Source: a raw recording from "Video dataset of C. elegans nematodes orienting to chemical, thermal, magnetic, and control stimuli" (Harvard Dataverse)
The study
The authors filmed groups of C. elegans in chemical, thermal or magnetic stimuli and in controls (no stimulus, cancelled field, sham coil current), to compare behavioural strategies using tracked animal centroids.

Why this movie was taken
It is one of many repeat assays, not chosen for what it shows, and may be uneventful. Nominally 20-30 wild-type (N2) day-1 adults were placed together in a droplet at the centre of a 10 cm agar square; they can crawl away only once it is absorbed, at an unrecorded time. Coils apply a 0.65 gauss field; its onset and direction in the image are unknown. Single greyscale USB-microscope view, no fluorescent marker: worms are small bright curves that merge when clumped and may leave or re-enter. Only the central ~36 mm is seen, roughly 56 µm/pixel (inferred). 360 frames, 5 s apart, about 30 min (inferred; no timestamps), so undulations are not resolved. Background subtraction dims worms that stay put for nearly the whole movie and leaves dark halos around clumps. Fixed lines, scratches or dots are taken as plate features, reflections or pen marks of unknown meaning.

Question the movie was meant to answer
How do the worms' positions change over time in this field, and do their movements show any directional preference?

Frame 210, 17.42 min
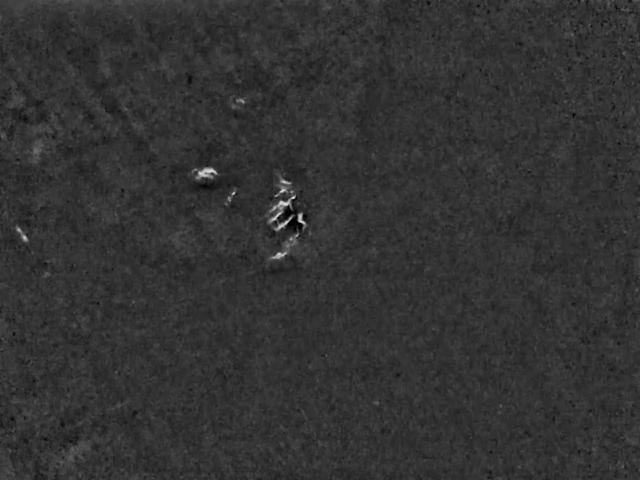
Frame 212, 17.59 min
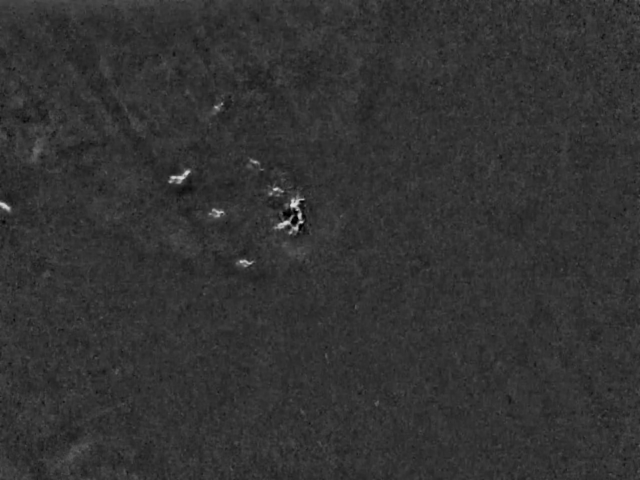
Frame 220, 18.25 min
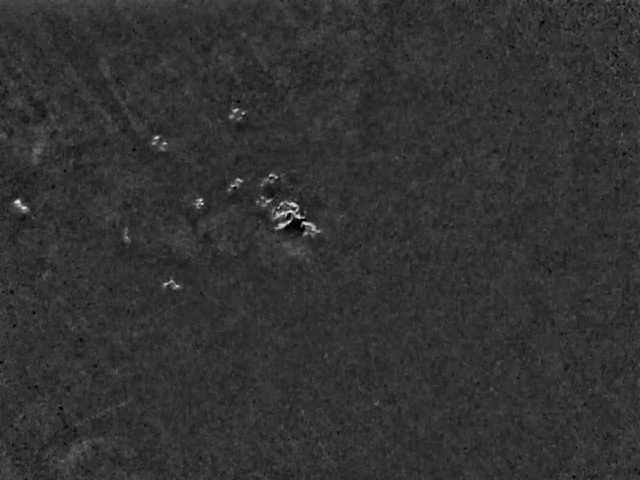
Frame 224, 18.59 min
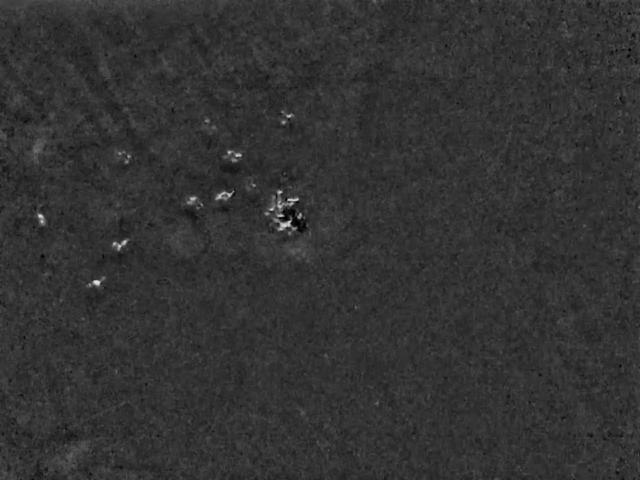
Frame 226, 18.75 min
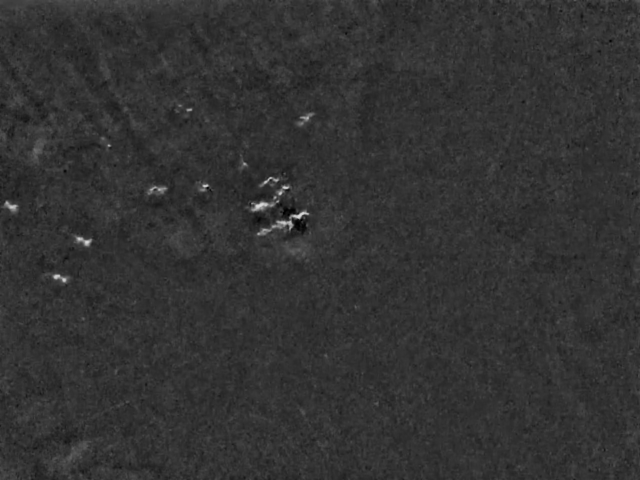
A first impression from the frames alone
Far-side adults curve round the group into the common half, apparently by opposite routes. In the frames, one adult about 3 mm out on the far side near 16.0-16.2 min curves past the group and joins the others by about 16.7 min. Two more from the far side pass round the opposite flank at about 20.8 min, and one reaches the common-half edge by about 23.3 min. If the routes are as they look, one group curved anticlockwise and the other clockwise, yet all ended in the same half. Inference: a single innate curving handedness would not produce this and place of escape does not explain it, whereas biased turning toward some cue would. Three animals could do it by chance, two others left on a different course, and the cue (field, odour, heat, trails, slope) is unknown.

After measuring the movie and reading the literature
Worms leaving the wrong side turn back
In this film three of five worms that moved out on the side opposite to the main traffic bent round the group, one over the top and two underneath, and then went the same way as most others; so few could be chance, but worms in this film as a whole did tend to steer back to that one direction, for a reason the film cannot show.

After release most worms in this film crawled to the left of the picture: 16 of 31 track pieces end at the left edge and none at the others. The first reader noticed worms that left on the right yet joined the left-going crowd, by opposite routes. In consecutive frames this is right. Near 16 min one worm got about 3 mm out on the upper right, reversed, bent sharply and passed above the group. Near 20.8 min two others passed below it; one reached the left edge at about 23.3 min. Two neighbours went north and were lost. Identities are uncertain where worms touch, but the routes are not. Frame selection or background subtraction did not create them.

These animals alone do not establish steering. Three of five returned, where about a quarter would by undirected wandering (p=0.10; p=0.26 if the close pair is one event). Another worm later drifted into the upper right.

The whole film gives more support. Small heading changes point back to the left (slope -0.30, shuffled -0.01 +/- 0.07), in 15 of 16 tracks, also when the direction comes from other tracks and when every track that went right is left out. There is no net handedness. A stray crossed to the left alone before the group dispersed, against crowding or trails as the only cause. The effect weakens when heading noise is reduced by lagging (-0.19, then -0.09, p=0.14), so part of it may be measurement. Biased turning in this film is therefore likely rather than proven.

The cause is untested. MTX6 steers similarly (-0.22), and is the only clear repeat in five other films. MTX1 and the sham show none; MTX4 and the cancelled-field plate give mixed results, and the latter drifts significantly. MTX7 is not significantly different from any control. MTX6 and MTX7 share background streaks, so a common set-up feature such as heat, light, slope or surface is at least as plausible as magnetism, and the field direction is unrecorded.

Combining abrupt reorientation with gradual steering is established for C. elegans taxis (PMC4653917). What is left is an example towards an unidentified cue, in a field where orientation is claimed and disputed. The preprint could not be read. Releasing single worms with the field rotated relative to the dish would decide.

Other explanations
1. Chance for the far-side animals: not excluded (p=0.10 to 0.26); about 20-25%. The whole-movie steering is harder to explain this way.

2. Shared innate handedness: opposite routes and mean turn 2.8 +/- 5.7 deg argue against it; under 5%. Individual handedness is not tested.

3. Following the clump edge, neighbours or tracks: about 15%. B and C pass 1-2 mm from the clump and near each other. Worm 1 passes about 3.5 mm away and the early stray went alone, in its own lane.

4. A non-magnetic plate or set-up cue (heat, light, slope, surface, odour): at least as likely as the field. MTX6 and MTX7 share background streaks (correlation 0.24; at most 0.16 in other pairs) and both drift left. MTX4 and MTX1, nominally the same field, have no significant drift (p=0.21, 0.97); the cancelled-field NOF4 does (R=0.30, p=0.004). Assays were rotated at random, so shared image direction does not mean shared field direction.

5. Detection, excerpting or processing: the routes are visible in consecutive frames, so background subtraction or frame selection did not create them. Noise is similar by quadrant (3.28 right, 3.42 left), worms are seen on the right, and no near-duplicate frames were found. Heading noise and averaging over 15 s can inflate the slope, as stated.

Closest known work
Nearest: PMC4653917 (passages opened). It states that chemotaxis and thermotaxis use abrupt reorientation and gradual steering (citing Iino and Yoshida 2009), and shows reversal and curve manoeuvres in acid avoidance. Same: the two manoeuvres. Differs: known cue. What is left as new is only an example on a plate with an unidentified cue.
PMC12324552 (passages opened): worms appear to leave turns oriented to a goal. Differs: sensory gradient, modelled.
PMC4525075 (passages opened): migration at an angle to a coil field, random when cancelled; end-point headings. Differs: no far-side paths in the passages read.
PMC5898907 (passages opened): per-assay headings, and arcs to one side of a magnet. Differs: one-sided arcs, magnet.
PMC5898909 and PMC9985618, passages opened: no magnetic orientation found; the first raises coil heat, the second that worms on a plate influence each other.
PMC7819614 (not opened; abstract): steering in thermotaxis.

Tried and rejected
Automatic far-side returns to the drift half: MTX7 4/5, MTX6 2/2, MTX4 4/4, MTX1 1/1, CURR5 2/6, NOF4 2/3. Too few and broken near the clump; the MTX7 list is not the same five animals as the visual one.
MTX4: main test p=0.19 and drift p=0.21, but most lagged versions negative (w3 lag 1 p=0.017, lag 2 p<0.01): steering there is neither shown nor excluded.
NOF4: 15 s steps p=0.22, but 10 s steps -0.22 with p<0.01: steering without a field is possible.
Plate differences: MTX7 minus others all include zero, narrowly for MTX4 (-0.53 to 0.00) and CURR5 (-0.64 to 0.02).
Convergence on a point versus parallel travel: no pattern (r=-0.13, 0.19).
P(improve) in a check: discarded, because almost any turn from a bad heading counts.
MTX6 blob counts include near-stationary objects. Many windows and lags were tried without correction for multiple tests.

